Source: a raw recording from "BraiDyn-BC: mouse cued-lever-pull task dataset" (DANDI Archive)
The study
The dataset links wide-field calcium imaging of mouse dorsal cortex to behaviour over 15 training sessions, in which water-restricted, head-fixed mice learn to pull a lever with the right forelimb within 1 s of a tone and hold it for water.

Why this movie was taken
It is one recording of many, not chosen for its content; an excerpt from training day 12 (77 of 193 trials rewarded). Awake female VGluT1-Cre::Ai162 mouse, 143 days old; GCaMP6s in excitatory neurons reports population calcium, not single cells. Imaged through intact skull: olfactory bulbs top, visual cortex bottom, left hemisphere left. Left panel: blue-excited fluorescence, fixed contrast. Right: blue minus violet dF/F (brighter = more active), -8.2% to +28.4% against each pixel's 25th percentile in the clip; some blood-flow signal may remain on vessels. 199 frames, 0-59.4 s, about 0.3 s each (9 raw frames averaged). No length scale. Missed tones: 3.9, 8.7, 13.2, 18.0, 22.5, 53.5 s. Tones with successful pulls: 32.2, 57.7 s; water: 32.6, 58.2 s. Lever pulls: 0.3 s, repeatedly 25.9-50.1 s, and 58.2-59.4 s. Licks occur throughout. Strongest body movement: 32-34 s.

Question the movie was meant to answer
Does cortex-wide activity change around tones, pulls, licks, water or body movement, and if so where and when?

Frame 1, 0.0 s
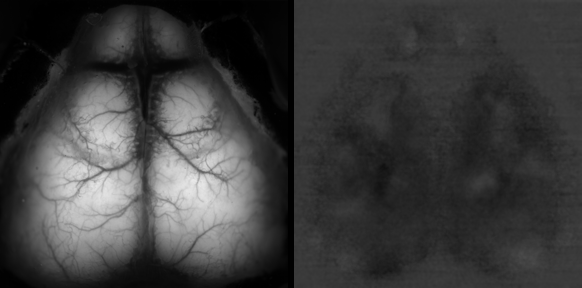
The dorsal cortex of this awake mouse is a connected sheet of frontal motor, somatosensory, parietal, retrosplenial and visual areas, with the olfactory bulbs in front. Its excitatory neurons carry GCaMP6s: spiking opens calcium channels, calcium binds the sensor, and fluorescence rises quickly but decays over roughly a second, so each patch reports the pooled activity of many cell bodies and their processes. Long-range and callosal axons normally couple areas within and between hemispheres. The task asks how this network responds when a tone should trigger a right-forelimb pull, controlled largely by left motor cortex, and when water, licking and body movement add sensory and arousal signals.

At this moment the cortex is quiet. Most of both hemispheres sits at or slightly below the low-activity reference, with no widespread wave. Activity is slightly higher in a small patch of the right hemisphere, probably trunk or hindlimb somatosensory cortex or neighbouring parietal cortex, while roughly matching territory on the left is lower. That asymmetry may be spontaneous local activity, though residual blood-flow signal could contribute near the vessels. The first tone is still 3.9 s away, but a lever pull comes at 0.3 s, so movement preparation cannot be excluded from this single frame.

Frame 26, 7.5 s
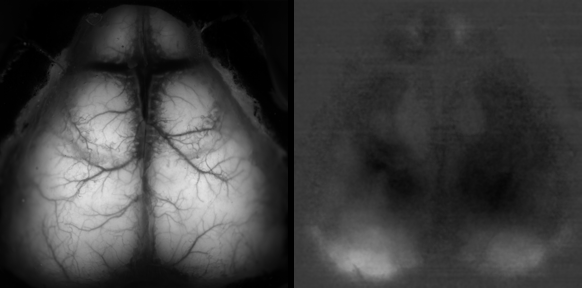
The cortex passes through several bilateral activity states, and the strongest follows the 0.3 s pull. By 1.2-1.5 s excitatory populations are active in both hemispheres, most strongly in lateral frontal and somatosensory territory, including probable limb and trunk areas, while medial frontal cortex stays relatively quiet. This symmetry suggests body-wide sensory feedback and arousal more than a right-forelimb command alone; no lick is listed then. The pattern is fading by 2.4 s, and lateral cortex falls below reference at 3.3 s.

Medial frontal cortex, probably secondary motor, leads the next rise at 3.6 s, as a lick is detected and before the 3.9 s tone, so the missed tone cannot have started it. Activity covers both hemispheres by 3.9-4.2 s. Medial frontal cortex subsides by 4.8 s and rises again at 5.1 s, just before licks at 5.2-5.5 s; lateral somatosensory cortex follows at 5.7-6.0 s. Bright midline vessels suggest that movement or imperfect light correction adds to both rises.

By 6.6-7.5 s both visual cortices are active, more strongly on the left, and parietal and medial somatosensory areas end low. With no tone, pull or lick listed then, this is probably spontaneous or state-related activity, though an unrecorded visual input is possible.

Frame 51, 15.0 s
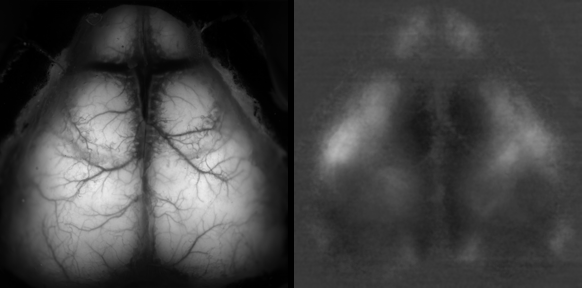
The cortex twice runs from a frontal-led state just before licking into broad lateral activity after a missed tone. At 8.1-8.4 s lateral frontal and somatosensory cortex lie far below reference on both sides, while medial frontal cortex stays near it. At 8.7 s frontal and probable barrel cortex fire together, too close to the tone to order and just before licks at 9.0-9.2 s. The same pairing at 12.3 s precedes the next licks (13.1 s) and tone (13.2 s), so that tone cannot have started it. The broad rise at 12.6 s probably includes movement or light-correction error, since the midline vessels brighten most.

Each time activity then moves outward. At 9.9 s and 13.8 s lateral frontal and probable limb and trunk somatosensory populations are strongly active, while medial frontal and probable barrel cortex are relatively low. This resembles the 1.2 s pattern without a listed pull, so a pull is not required. Limb somatosensory cortex is about 6 percentage points higher on the left at 9.6 s, again without a pull.

By 15.0 s the response has contracted to anterolateral strips, plausibly orofacial sensorimotor cortex, while medial frontal cortex falls low. The last lick contact was at 13.4 s, so the strips outlast detected licking; other face movements or slow sensor decay could sustain them.

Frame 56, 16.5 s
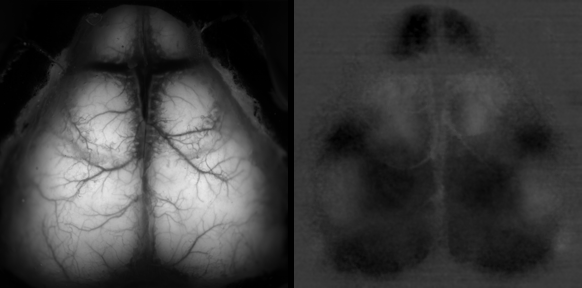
The cortex swings from lateral to medial frontal activity with no tone, pull or lick listed, so this sequence is probably driven by internal state or unrecorded small movements. The probable orofacial sensorimotor strips fade within about 0.6 s, and by 15.9 s excitatory activity is low across most of both hemispheres. At 16.2 s those strips are the lowest cortical territory. Since the reference is already each pixel's low quartile, they have not merely returned to rest. Reduced excitatory drive or local inhibition could quiet them, but delayed blood inflow, imperfectly corrected, could deepen the dip where activity had just been strongest.

By 16.5 s medial frontal cortex, probably secondary motor, and more weakly probable barrel cortex rise on both sides, while the posterior ends of the strips and trunk-parietal cortex stay about 6% below reference and visual areas are low. This resembles the 8.7 s state. It precedes the next detected lick by about 0.3 s, so preparation to lick is possible, and the 18.0 s tone by 1.5 s, so a tone is not required; tone anticipation remains possible.

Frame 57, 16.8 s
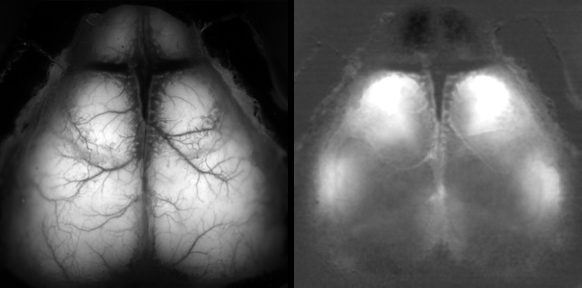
Excitatory populations in frontal motor cortex and probable barrel cortex now fire together in both hemispheres, turning the weak rise at 16.5 s into a strong burst within one 0.3 s step, as a lick bout begins (16.8-17.2 s). The frontal peak is anterior and spares the strip beside the midline, so it probably includes anterolateral and secondary motor cortex. In other mice, tongue-jaw motor cortex ramps toward lick onset and a focal frontal region is needed for delayed licking (PMC8285666). The peak's sharp posterior edge on the right follows a vessel and should not be read as an area border.

Motor and barrel cortex are known to be reciprocally connected (PMC5271607), and callosal axons could help synchronise the two sides. Licking, with any whisking or arousal that accompanies it, is a plausible driver, but whether the burst led the first lick is not resolved and whiskers are not reported here. It precedes the 18.0 s tone by 1.2 s with no pull listed, so neither started it.

The suppressed strips jump from about 6% below reference to well above it, and retrosplenial cortex rises too, whereas visual cortex recovers only to reference. The tissue margins brighten slightly, so small movement may add to the general rise, but hardly to these focal patches.

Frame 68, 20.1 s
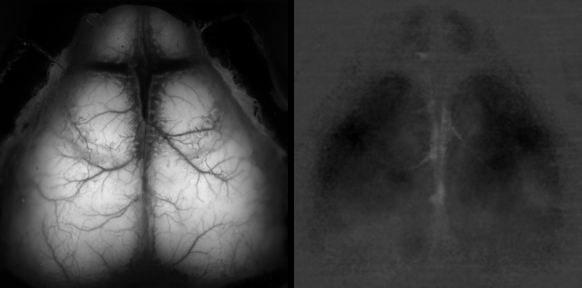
The frontal-barrel burst gives way to a bilateral wave of lateral frontal and somatosensory activity during and after the 16.8-17.2 s licks, then to cortex-wide quiet. By 17.4 s activity has spread laterally and posteriorly. By 18.0 s probable trunk and limb cortex, or adjoining parietal cortex, is strongly active, while medial frontal and barrel cortex are relatively low. This is the state I described after missed tones, but here it is developing before the 18.0 s tone, so the tone is not required; feedback from licking is a likelier driver. Activity then falls without a listed pull, with no clear added tone response.

The olfactory bulbs, low at 16.8 s, peak around 18.6-18.9 s as cortex fades. Sniffing probably drives their excitatory cells, although breathing and odour are not reported.

Barrel and medial frontal cortex dip first, by 19.5 s; the later-active anterolateral strips are deepest by 20.1 s. The dips thus roughly follow the order of activation, as at 16.2 s, fitting either post-activity inhibition or delayed, imperfectly corrected blood inflow.

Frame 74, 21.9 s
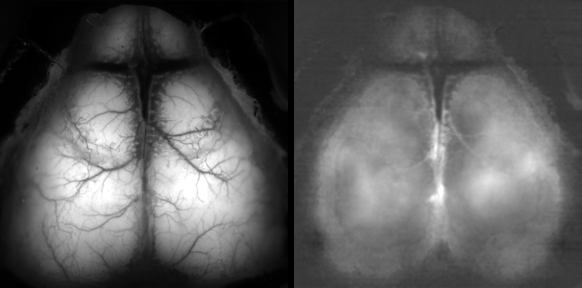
Excitatory populations in lateral frontal and somatosensory cortex rebound from the 20.1 s low, quieten, then fire again more posteriorly, all before the 22.5 s tone and with no pull listed. By 20.4-20.7 s both lateral territories are active, including the strips that had been deepest, a reversal fast enough to weaken slow blood inflow as the main cause of that dip.

By 21.0-21.3 s medial frontal cortex falls low, while two small mirror-image foci stay active, probably in posterior parietal or trunk somatosensory cortex; callosal coupling or shared thalamic input could pair them. At 21.9 s broader parietal-trunk activity follows, stronger on the right and visible in raw fluorescence too, with another right lateral focus, probably face or secondary somatosensory cortex. It begins with the rise at 21.6 s, before the lick contact at 21.9-22.0 s, and mean body movement over 20-22 s is twice the session average, so movement feedback or arousal may drive it.

The midline vessels switch on and off within 0.3 s steps, along with the margins. Movement or imperfect light correction fits this better than slow blood flow, and probably inflates the general rise at 20.4, 21.6 and 21.9 s.

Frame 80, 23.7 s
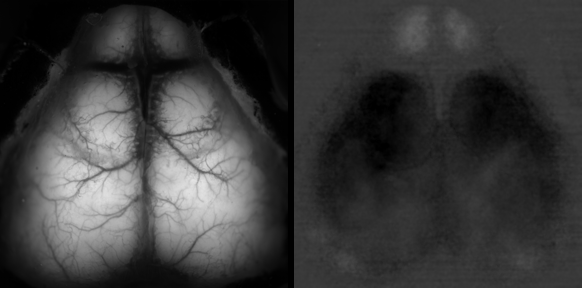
The parietal-trunk burst peaks before or at the 22.5 s tone, then cortex falls quiet while the olfactory bulbs become active. Excitatory populations are already strongest at 22.2-22.5 s, with limb cortex about 8 percentage points higher in the right hemisphere, and fade by 22.8 s, so this missed tone starts no visible added cortical response. The burst persists as the midline vessels lose their excess signal, which supports neural activity there. It follows a brief lick contact at 21.9-22.0 s, so feedback from licking or body movement could sustain it.

The lateral focus borders a dark patch matching probable barrel cortex, which supports reading it as adjoining face or secondary somatosensory cortex.

Both bulbs rise from 22.5 s, are strongest around 22.8-23.1 s and outlast the cortical burst. As after 18.0 s, sniffing is likely; the tone might prompt it.

By 23.7 s frontal and anterolateral cortex drop well below reference, deepest on the left, while the formerly strongest parietal cortex is so far less depressed. Withdrawn excitatory drive, local inhibition or residual blood signal could each contribute.

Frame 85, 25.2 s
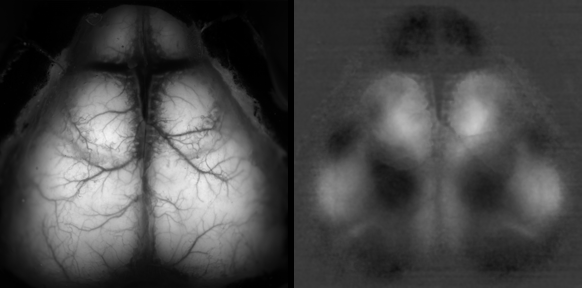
The cortex re-enters the frontal-barrel state seen at 16.8 s, building it in two steps. By 24.3 s excitatory populations in probable secondary and primary motor cortex leave their low and fire on both sides, with weaker retrosplenial and barrel activity. These partly subside, then frontal and barrel cortex surge together at 25.2 s. Frontal activity thus leads again, which fits motor cortex helping to recruit barrel cortex, though whisking or arousal could drive both.

The first pull of the coming series and the next lick are both listed 0.7 s away, so preparation for either is possible. However, the near-symmetry shows no left motor bias expected for a right-forelimb command, and the same state arose at 16.8 s with licking but no pull.

Probable orofacial cortex, trunk-parietal cortex and visual cortex stay low. Trunk-parietal cortex deepens about 2 s after its burst, fitting a dip that follows activity with a delay. The olfactory bulbs fall below reference by 24.3 s and are lowest at 25.2 s, perhaps as sniffing changes.

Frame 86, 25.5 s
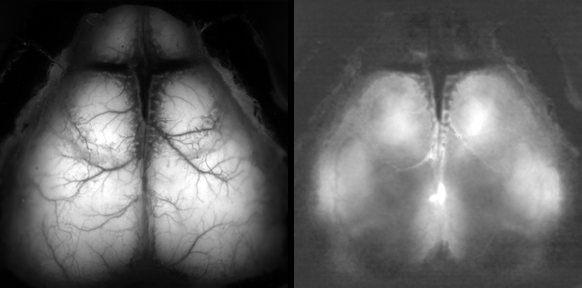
The frontal-barrel state strengthens just before the pull and lick at 25.9 s, and activity begins to spread. Excitatory populations in motor and barrel cortex keep the same bilateral foci as at 25.2 s. Their added brightness is weak evidence for more firing, because the previously suppressed orofacial strips and trunk-parietal patches rise even more in the same 0.3 s step, to about 12% and 9% above reference, and the olfactory bulbs return to it. The midline sinus, its branches and the tissue margins light up too, so movement or imperfect light correction probably lifts the whole map.

Retrosplenial cortex gains more than visual cortex, though no more than limb-trunk cortex, on both sides and as a diffuse band wider than the sinus. It is known to connect with secondary motor cortex, so real recruitment is plausible, though signal spreading from the sinus could add to it.

The pull and lick are 0.4 s away, so the mouse may already be shifting posture or preparing either movement. Motor cortex still shows no left bias, so a specific right-forelimb command remains unproven.

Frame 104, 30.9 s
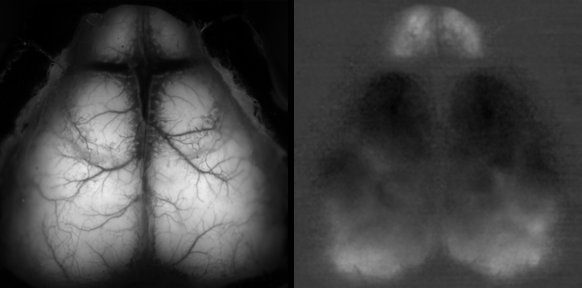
The cortex leaves the frontal-barrel state as repeated pulling begins, and activity moves outward and then backward. By 26.4 s excitatory populations in lateral frontal and limb-trunk somatosensory cortex are active on both sides, while medial frontal and barrel cortex become relatively low. Trunk-parietal cortex is strong at 27.3 s. By 28.2 s the probable orofacial strips dominate, and a broader state follows by 29.1 s. A similar outward spread followed the 16.8 s burst without a pull, so pulling is not required, though forelimb feedback may prolong it here. The only lick contact is at 25.9 s. Left motor cortex shows no clear bias, and limb cortex is higher on the right until about 27.3 s despite right-forelimb pulls.

Visual cortex becomes the most active area from about 29.1 s, more strongly on the right at 29.7 s, with no pull or lick listed then; state or an unrecorded visual input could drive it. The olfactory bulbs rise while cortex is active and are strongest around 29.1 s, so sniffing is likely.

By 30.9 s frontal cortex lies about 5% below reference and barrel cortex is near it, while visual cortex and the bulbs stay active. That contrast suggests regional withdrawal of drive, perhaps with some residual blood signal, and it precedes the 32.2 s tone.

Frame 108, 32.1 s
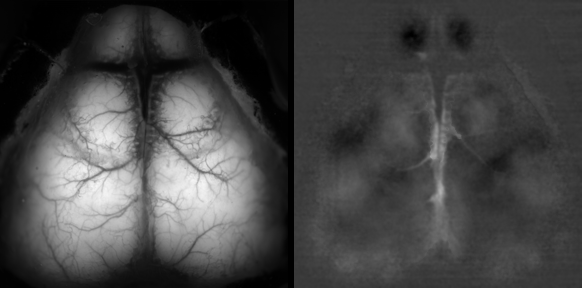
Motor cortex comes out of a deep bilateral low and starts to re-enter the frontal-barrel state around the rewarded tone. Excitatory activity in frontal and anterolateral cortex is lowest at 31.2 s. Medial frontal cortex recovers first, rising at 31.5 s and close to reference by 31.8 s, while the anterolateral strips stay deep and their posterior ends are last. At 32.1 s motor cortex and probable barrel cortex rise weakly on both sides. Movement or imperfect light correction probably exaggerates this rise, since the midline vessels and skull margin brighten in the same step.

The medial-first recovery repeats the 16.2-16.5 s sequence and fits firing returning to motor circuits first. Its speed suggests that slow blood inflow alone does not explain the low.

Visual cortex quietens, and the olfactory bulbs fall from high to below reference by 31.5 s, deepening by 32.1 s, perhaps as sniffing changes. Recovery from the low begins before the 32.2 s tone, but the rise at 32.1 s is too close to it to separate preparation from response. The lever is first logged as pulled at 32.2 s too, so that movement was probably under way or prepared before the tone could drive it. Motor cortex shows no clear left bias.

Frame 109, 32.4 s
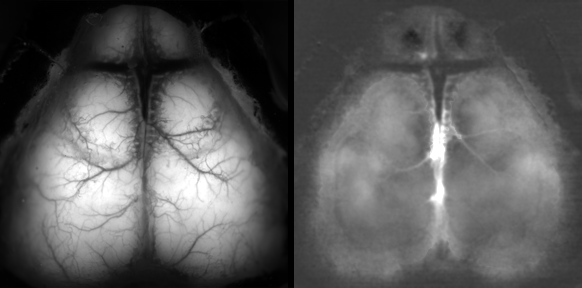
Motor and barrel populations strengthen on both sides just after the rewarded tone and first pull contact, and activity now reaches lateral somatosensory cortex. Frontal motor cortex brightens diffusely. The clearest local gain is a mirrored lateral pair at the formerly suppressed posterior ends of the orofacial strips and adjoining face or secondary somatosensory cortex; probable barrel cortex gains less. Orofacial movement, whisking or body feedback could drive them. The tone at 32.2 s may add arousal, though recovery from the preceding low had already begun. Water and the first licks come at 32.6 s, so reward is unlikely to explain it, but preparation to lick is possible.

Much of the widespread rise is probably not neural: the midline sinus, skull margins and bulb surroundings brighten together as the strongest body movement begins. The strips nevertheless climb to about 11% above reference, beyond recovery, while the olfactory bulbs only return to it. Cortex beside the frontal midline stays relatively low. Limb cortex is slightly higher on the left, but motor cortex shows no convincing left bias, so any right-forelimb command is hidden within a bilateral, movement-related state.

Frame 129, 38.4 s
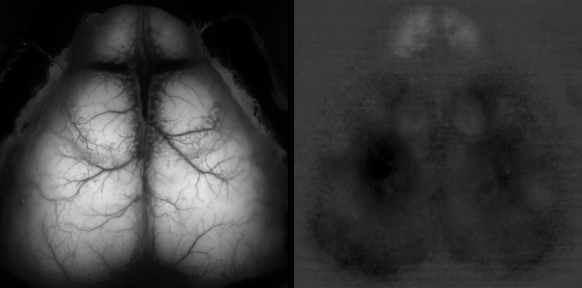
Excitatory populations fire strongly in lateral frontal and limb-trunk somatosensory cortex just after the pull and water, then withdraw into smaller areas. At 33.3 s activity is bilateral but higher on the left, by about 6 percentage points in limb cortex and 3-4 in frontal cortex. The limb bias is no larger than at 9.6 s without a pull, but the frontal bias is the largest so far. Right-forelimb feedback is plausible; water, licking and the strongest body movement overlap, so no single cause can be isolated. Medial frontal and barrel cortex stay relatively low.

By 35.4 s the probable orofacial strips dominate, although it falls between lick bouts (32.6-33.9 and 35.9-36.1 s). At 36.3-36.6 s, as pulling ends, the paired trunk-parietal foci and lateral somatosensory cortex are stronger; the midline vessels brighten too, but these focal peaks exceed that likely artefact. By 36.9 s limb cortex is higher on the right, so its bias does not track right-forelimb pulling.

By 38.4 s most cortex is below reference and raw fluorescence has dimmed. The deepest dip lies where left limb cortex peaked five seconds earlier, favouring suppression or delayed blood signal after activity. Small medial frontal patches recover relative to surrounding cortex, while the olfactory bulbs remain weakly active, consistent with sniffing.

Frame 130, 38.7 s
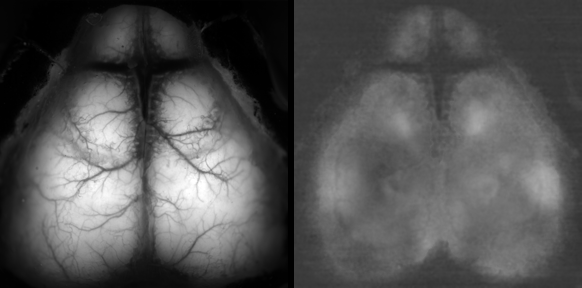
Excitatory populations in frontal motor and probable barrel cortex fire again on both sides, bringing the cortex out of its low into a version of the frontal-barrel state within one 0.3 s step, as a new pull (38.6 s) and lick bout (38.7-39.0 s) begin. The frontal foci grow from the small medial patches that had begun recovering at 38.4 s, so medial frontal cortex again recovers early. They are more compact than at 16.8 s, probably part of secondary motor cortex. Retrosplenial cortex rises more diffusely.

Part of the cortex-wide lift may be movement or imperfect light correction, but the frontal midline sinus stays dark, and the foci stand well above it. Slow blood inflow is unlikely to produce so sharp a rise.

Left limb somatosensory cortex stays lower than the right by about 6 percentage points as the right-forelimb pull starts, so its dip outlasts the wider recovery. The lateral focus is also stronger on the right, opposite to a right-forelimb bias. The pull and licks start together here, so either movement, or whisking and arousal with them, could accompany the burst; no tone or water occurs. The olfactory bulbs stay active, unlike at 25.2 and 32.1 s, so their low is not a fixed part of this state.

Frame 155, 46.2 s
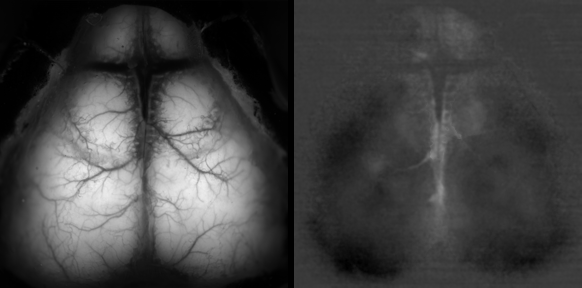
The cortex alternates between opposed bilateral states, rises once more, then falls quiet, with no tone or water listed. At 39.9 s the probable orofacial strips are active, after licks ended at 39.0 s. Trunk-parietal cortex is deeply low by 40.8 s, and at 41.1 s excitatory populations fire strongly in frontal motor and barrel cortex while it stays low, most on the left. This burst meets a pull at 41.2 s and licks at 41.4 s. By 42.6 s the pattern reverses: trunk-parietal cortex is strongly active, while medial frontal and barrel cortex are relatively low. Long-range competition or shifting thalamic drive could produce the switch. It repeats the 25-27 s order, and limb cortex is higher on the right, so right-forelimb pulls alone do not explain it. Visual cortex is mildly active at 41.1 s, so its earlier low is not a fixed part of the frontal-barrel state.

Activity ebbs by 43.2 s, then trunk-parietal and limb cortex rise again at 43.8-44.1 s with a pull and lick at 43.6-43.8 s, before fading from 44.4 s. By 45.9 s the whole cortex is evenly low. At 46.2 s medial frontal cortex begins to recover as the lever is pulled, and a faint left focus, probably limb cortex, could reflect pulling. The midline vessels are bright despite the quiet cortex, so movement or delayed blood flow may contribute there.

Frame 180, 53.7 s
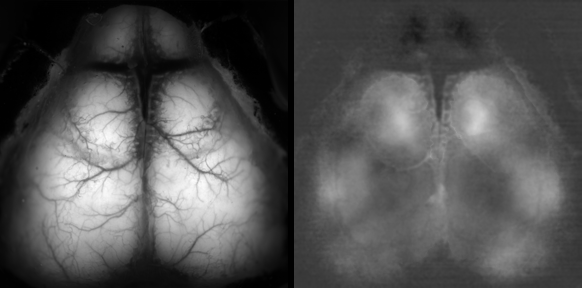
The cortex completes two further cycles, one with pulling and one around the last pull, then enters the frontal-barrel state around the missed 53.5 s tone. By 47.4 s excitatory populations fire strongly in paired trunk-parietal foci and lateral frontal cortex, after licks at 46.8-47.2 s and during a pull, while medial frontal and barrel cortex are relatively low. At 48.0 s limb cortex is about 10 percentage points higher on the right, opposite to a right-forelimb bias. Visual cortex and the olfactory bulbs are stronger at 48.3-48.6 s, but most cortex is quiet by 49.5-49.8 s.

Frontal cortex rises again at 50.1 s with the last pull, joined by barrel and lateral cortex at 50.4 s as licks are detected. The orofacial strips outlast this, fading by 51.3 s. By 52.5 s those strips and limb-trunk cortex lie far below reference, while visual cortex is active, especially on the right. Such selective activity suggests regional changes in drive rather than uniform silencing.

Medial frontal cortex recovers by 53.1 s, before the tone, so the tone did not start it. At 53.7 s frontal motor and barrel cortex fire strongly on both sides as licks begin, while the bulbs fall below reference. The similar state around the rewarded 32.2 s tone shows that motor cortex activation alone does not ensure a successful pull.

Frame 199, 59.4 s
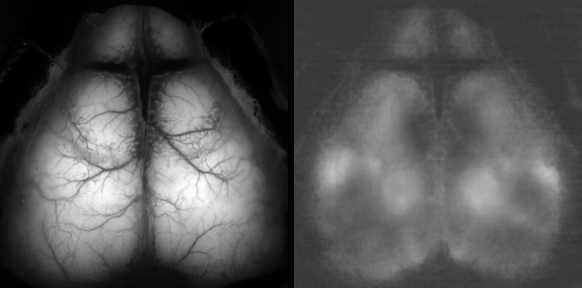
The cortex runs through the familiar sequence after the missed tone, then activates again, more weakly, around the rewarded pull. By 54.6-54.9 s excitatory populations fire strongly in lateral frontal and limb-trunk cortex while medial frontal and barrel cortex are relatively low; by 55.5 s the probable orofacial strips dominate, though the last lick contact was at 54.0 s. At 57.0-57.3 s medial frontal cortex is moderately active, with weaker barrel activity, before the 57.7 s tone and the next licks at 57.9 s. It has partly subsided at 57.6 s, when the strips' posterior ends are deeply low, trunk-parietal cortex and the olfactory bulbs mildly so. A moderate frontal-barrel state thus precedes this successful trial without any listed event, and a strong one at tone onset is not needed.

At 58.5 s activity is broad, after the pull and water at 58.2 s and during licking, with little excess signal in the midline vessels. By 59.4 s paired trunk-parietal and lateral somatosensory foci stand out, and the bulbs recover. Body feedback, water or licking could drive them, but similar foci appeared without reward. Limb cortex is only about 2 percentage points higher on the left, weakening a right-forelimb reading of the bias at 33.3 s. Bilateral state changes overlap task events, and the frontal-barrel state often starts before the tone.

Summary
Excitatory neurons across the dorsal cortex are coupled by long-range, callosal and thalamic connections, and GCaMP6s reports their pooled activity with a lag. From a quiet start at 0.0 s, the cortex moved through a few bilateral states. In one, frontal motor and probable barrel cortex were active together (clearest at 8.7, 12.3, 16.8, 25.2-25.5, 38.7, 41.1 and 53.7 s, weaker at 3.6, 32.1, 50.1 and 57.0 s). Several times activity then passed to lateral frontal and limb-trunk cortex, followed by paired trunk-parietal foci or probable orofacial strips, and then a low. The order was loose, not fixed. Lows were regional: at 38.4 s left limb cortex was deepest while small medial frontal patches recovered and the olfactory bulbs stayed active. After the first rewarded pull, activity was strong and left-biased at 33.3 s; after the second, at 59.4 s, it was nearly symmetric. Licking and other movements, with shared arousal, probably drive much of this, with inhibition or withdrawn drive ending each state.

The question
Partly. The most consistent timing is with licking: all eleven frontal-barrel states appear within 0.9 s before, or together with, the start of one of the 16 brief lick bouts, and broad lateral and trunk-parietal activity usually follows 0.6-1.2 s after lick onset. Tones are hard to separate because each falls within about 1.2 s of a lick bout, but frontal activity precedes the tones at 3.9, 13.2, 18.0, 53.5 and 57.7 s, and the 22.5 s tone adds no visible response. The link to pulls is weaker. Lateral frontal and limb-trunk activity follows pull, water, licks and body movement at 33.3 s, but also appears without a pull at 9.9 and 13.8 s. The limb left bias at 33.3 s is matched at 9.6 s without a pull and reversed at 48.0 s during one, so it is poor evidence for right-forelimb activity. Two rewarded trials, overlapping events and 0.3 s sampling prevent separating causes.

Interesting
First, the frontal-barrel state recurs irregularly, 2.4-9 s apart, and tends to come just before licking, more than shifted lick times would give. It is not simply a lick command, because it also recurs in this mouse's day-9 recording, where no licks were detected. Whisking, arousal or movement preparation could produce both. I am fairly confident of the timing, unsure of the cause. Whisker, jaw and pupil video over many trials would test it.

Second, recently active areas often fall below reference, as left limb cortex does at 38.4 s, and the orofacial strips are low before several lick bouts (for example 8.4, 16.2-16.5, 31.8, 53.4 and 57.6 s). In a delayed-licking task, brief orofacial suppression helps withhold premature licks (PMC8285666), so active inhibition is plausible here, but residual blood signal remains possible. I am confident of the dips, unsure of their cause. Electrode recordings of spiking alongside independent haemoglobin imaging would decide.

Third, the olfactory bulbs vary partly independently of cortex: low at 16.8 s, active at 38.4 s when cortex is quiet, and active at 59.4 s alongside it. Changing sniffing is plausible, since bulb output cells in awake mice follow sniff timing (PMC3610170). I am fairly confident of the dissociation but not its cause. Nasal airflow recording and brief naris block would test it.

